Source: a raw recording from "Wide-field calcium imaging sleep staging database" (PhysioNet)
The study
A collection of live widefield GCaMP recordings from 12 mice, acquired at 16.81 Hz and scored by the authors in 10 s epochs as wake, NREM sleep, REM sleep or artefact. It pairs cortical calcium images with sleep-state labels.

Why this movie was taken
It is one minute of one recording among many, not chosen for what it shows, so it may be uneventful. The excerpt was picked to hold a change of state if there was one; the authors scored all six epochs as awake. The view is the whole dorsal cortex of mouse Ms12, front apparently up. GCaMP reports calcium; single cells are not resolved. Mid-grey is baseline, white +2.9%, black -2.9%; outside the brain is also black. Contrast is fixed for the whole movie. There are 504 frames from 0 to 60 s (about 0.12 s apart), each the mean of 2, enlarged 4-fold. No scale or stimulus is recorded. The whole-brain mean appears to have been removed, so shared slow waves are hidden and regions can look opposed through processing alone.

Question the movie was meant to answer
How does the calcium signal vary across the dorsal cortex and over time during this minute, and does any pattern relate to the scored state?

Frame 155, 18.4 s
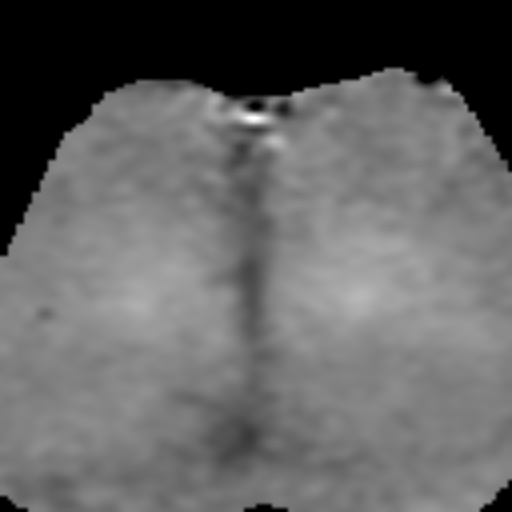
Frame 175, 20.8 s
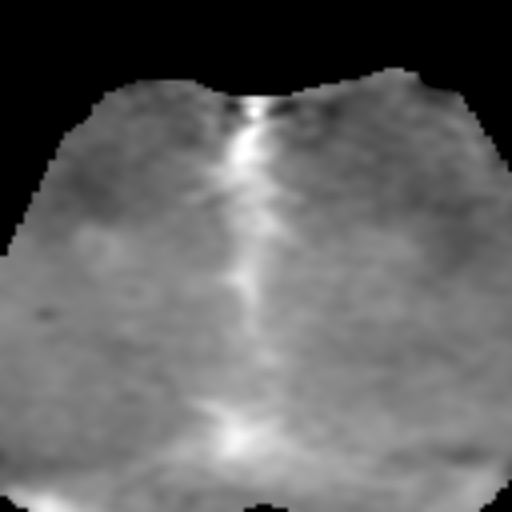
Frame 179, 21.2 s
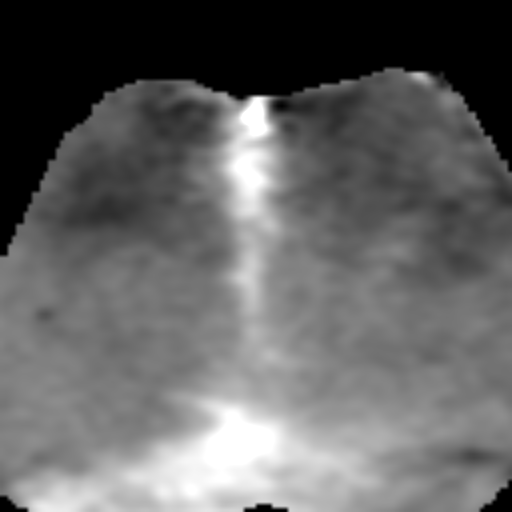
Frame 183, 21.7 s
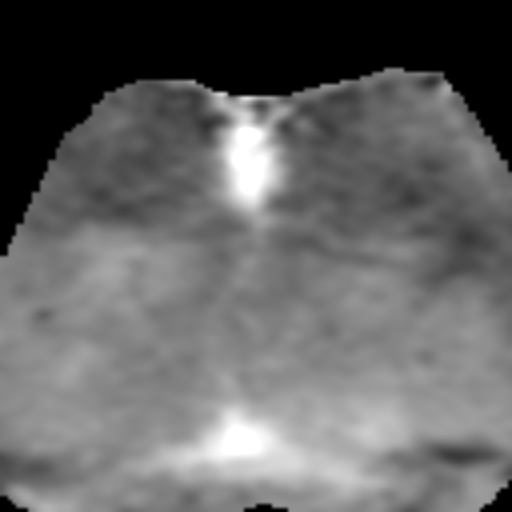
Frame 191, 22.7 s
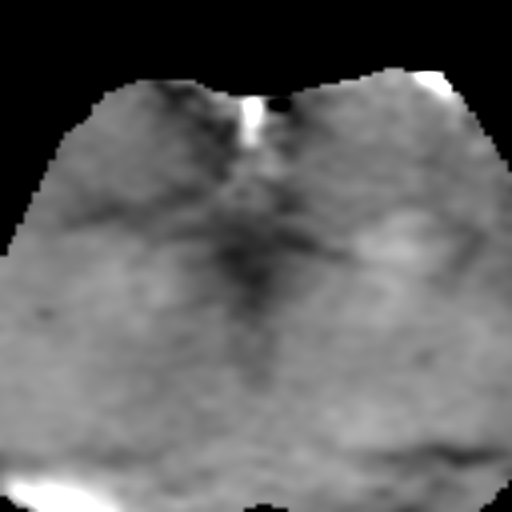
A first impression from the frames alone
A negative copy of the midline pattern comes about 2.4 s before the positive surge. Seen: at 18.4 s the midline and a posterior patch darken abruptly, with a vein-like branch, while central cortex rises on both sides. At 20.8 s much the same midline-plus-posterior geometry appears with opposite sign while frontal cortex falls. Inference: one spatial mode may have been driven in both directions. If the sinus holds little GCaMP, subtracting the whole-brain mean makes it report the inverse of the removed global signal, so 18.4 s could mark a global rise and 20.8 s a global fall. The sinus might then give an unintended readout of the hidden global activity, including slow waves. The later separation of frontal, middle and posterior midline shows this cannot be the whole explanation.

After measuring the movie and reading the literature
Midline vein flips dark to bright, likely artefact
In an awake mouse the line of the brain's main midline vein dimmed for a few seconds and then flashed bright; this is more likely blood or brain-movement contamination than a hidden readout of brain-wide activity, but the test that would settle it needs raw data that are not available.

Untested first. The deciding comparison, sinus trace against the true whole-brain mean, needs unprocessed data that are not here; nor is there behaviour or a blood-reflectance trace. What follows on cause is inference.

What is seen. The midline, where the superior sagittal sinus lies (position inferred), and a posterior patch darken before they brighten. Frame 155 holds the lowest mid-midline (-0.84%) and posterior (-1.11%) values of the first 20.5 s, with central cortex raised on both sides. It is a dip on a ramp of about 4 s, not an abrupt event. From frame 174 the tree turns bright (posterior to +2.9%) and frontal cortex falls about 1%. The inversion is confined to the vein tree: map correlation -0.70 in the midline band, +0.25 outside.

Does it repeat? The bright surge recurs six times in three of three other Ms12 movies with similar maps (r 0.71-0.84). The slow dark lead-in clearly recurs before none of five testable ones. A brief dark flip comes 0.2-0.6 s before two of six, and in Ms12_fc3 it is a full dark copy with branches, reversing between consecutive frames. Ms9 shows the dark tree, mostly in wake, with no surge detected; Ms2 shows neither.

Hidden global readout? Evidence is mixed but mostly against. For it: midline pieces usually move together (mid/post positive in 16 of 17 surge-free Ms12 epochs), and in Ms9 midline and central cortex oppose each other. Against it: the shared fast signal is at most 0.12% in those epochs, near zero or negative in Ms2, and lower in NREM than wake in Ms9, although an injected 0.2% signal is recovered. Sinus delta does not mark sleep in two small samples.

Could processing cause it? Mean removal can shift all pixels together and, by uniform subtraction, could make a passive sinus look inverse; it cannot create the sinus-to-flank contrast or unequal depths along the tree by itself. If done by regression it can scale pixels unequally, and the method is not stated. Averaging two frames can alias fast pulsation. The display fixes contrast; the excerpt gives one main-movie event.

Best explanation: residual blood and movement contrast over the dural sinuses around movement (about 70%), with real bilateral cortical activity likely contributing. Nearest paper opened, PMC12119086, shows vessel-driven fluorescence at locomotion onset in GFP mice and suspects this sinus. What remains is a caution about midline pixels, counted in two mice only.

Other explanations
A. Sinus as inverse readout of a subtracted global mean (first reader): about 15% as main explanation. Decisive test (true mean) cannot be run.
FOR: three midline pieces negative together at f155 (-0.67, -0.84, -1.11). Dark tree plus central rise recurs in fc3 and Ms9. In Ms9 the midline is anticorrelated with central cortex beyond null (mid -0.26, post -0.48) and with its flanks in wake (-0.55, -0.34, -0.10), with mid/post r 0.64-0.75 in wake. In Ms12, mid/post fast r is positive in 16 of 17 surge-free epochs. In quiet stretches slow mid/post r is positive in 5 of 7 for Ms12 and 2 of 2 for Ms9. Uniform subtraction leaves the sinus-minus-flank contrast unchanged (algebra), so 'same size before removal' would not refute it.
AGAINST: shared fast signal is small, -0.02 to 0.12% in 17 surge-free Ms12 epochs and -0.05 to 0.02% in Ms2's six epochs, five of them NREM, while a 0.2% injected shared signal is read as 0.17-0.33%. In Ms9 it is lower in NREM (0.04-0.08%) than wake (0.10-0.14%), opposite to what large NREM slow waves predict. Sinus delta does not separate states (Ms9 NREM 0.120/0.095/0.093, wake 0.205/0.092/0.104; Ms2 wake 0.098, NREM 0.058-0.124; small samples). Slow mid/post r turns -0.42 (fc3) and -0.47 (Ms2), -0.06 in the main movie. In the main movie mid midline and central cortex are not anticorrelated (0.10). If removal was by regression, a linear readout would cancel over the fitted run; the method is not stated.
B. Real bilateral cortical rise with the sinus merely passive: about 12% as main cause, likely a contributor.
C. Noise: under 2%.
D. Heartbeat/breathing alias: dips 0.71 s apart, but the same lag-6 autocorrelation occurs elsewhere (up to 0.31); not supported.

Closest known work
Nearest opened: PMC12119086, GFP two-photon and widefield in awake mice. Same: activity-independent changes at movement onset, vessel-shaped patterns, sagittal sinus suspected near midline, signal within a vessel ROI used as a proxy for its calibre, movement artefacts discussed. Differs: GFP, no mean-removed whole-cortex maps, no posterior confluence, no dark-to-bright flip. Left as new: only a descriptive case of sign reversal of the sinus tree in processed GCaMP data.
PMC11177117 (keyword passages only): bone over the sinus left intact; no result on its signal.
No paper found using the sinus as an inverse global readout (titles and abstracts only).

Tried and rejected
Single-frame noise (ramp exceeds all earlier windows). Whole-field inversion (off-midline r +0.25). Regular 0.71 s rhythm. Slow dark phase as a reliable precursor (0 of 5 testable other surges). Sinus delta as a sleep marker (no separation in 2 movies). General midline/central-cortex anticorrelation: mid r fc4 0.10, fc6 0.34, fc3 0.04, fc2 0.21, Ms9 -0.26, Ms2 0.59; only Ms9 negative beyond null. For the posterior patch: -0.24, -0.02, -0.30, 0.20, -0.48, -0.32; fc4, fc3, Ms9 and Ms2 negative beyond null. My first version said the dark-to-bright order hardly recurs; the fc3 frames corrected this.

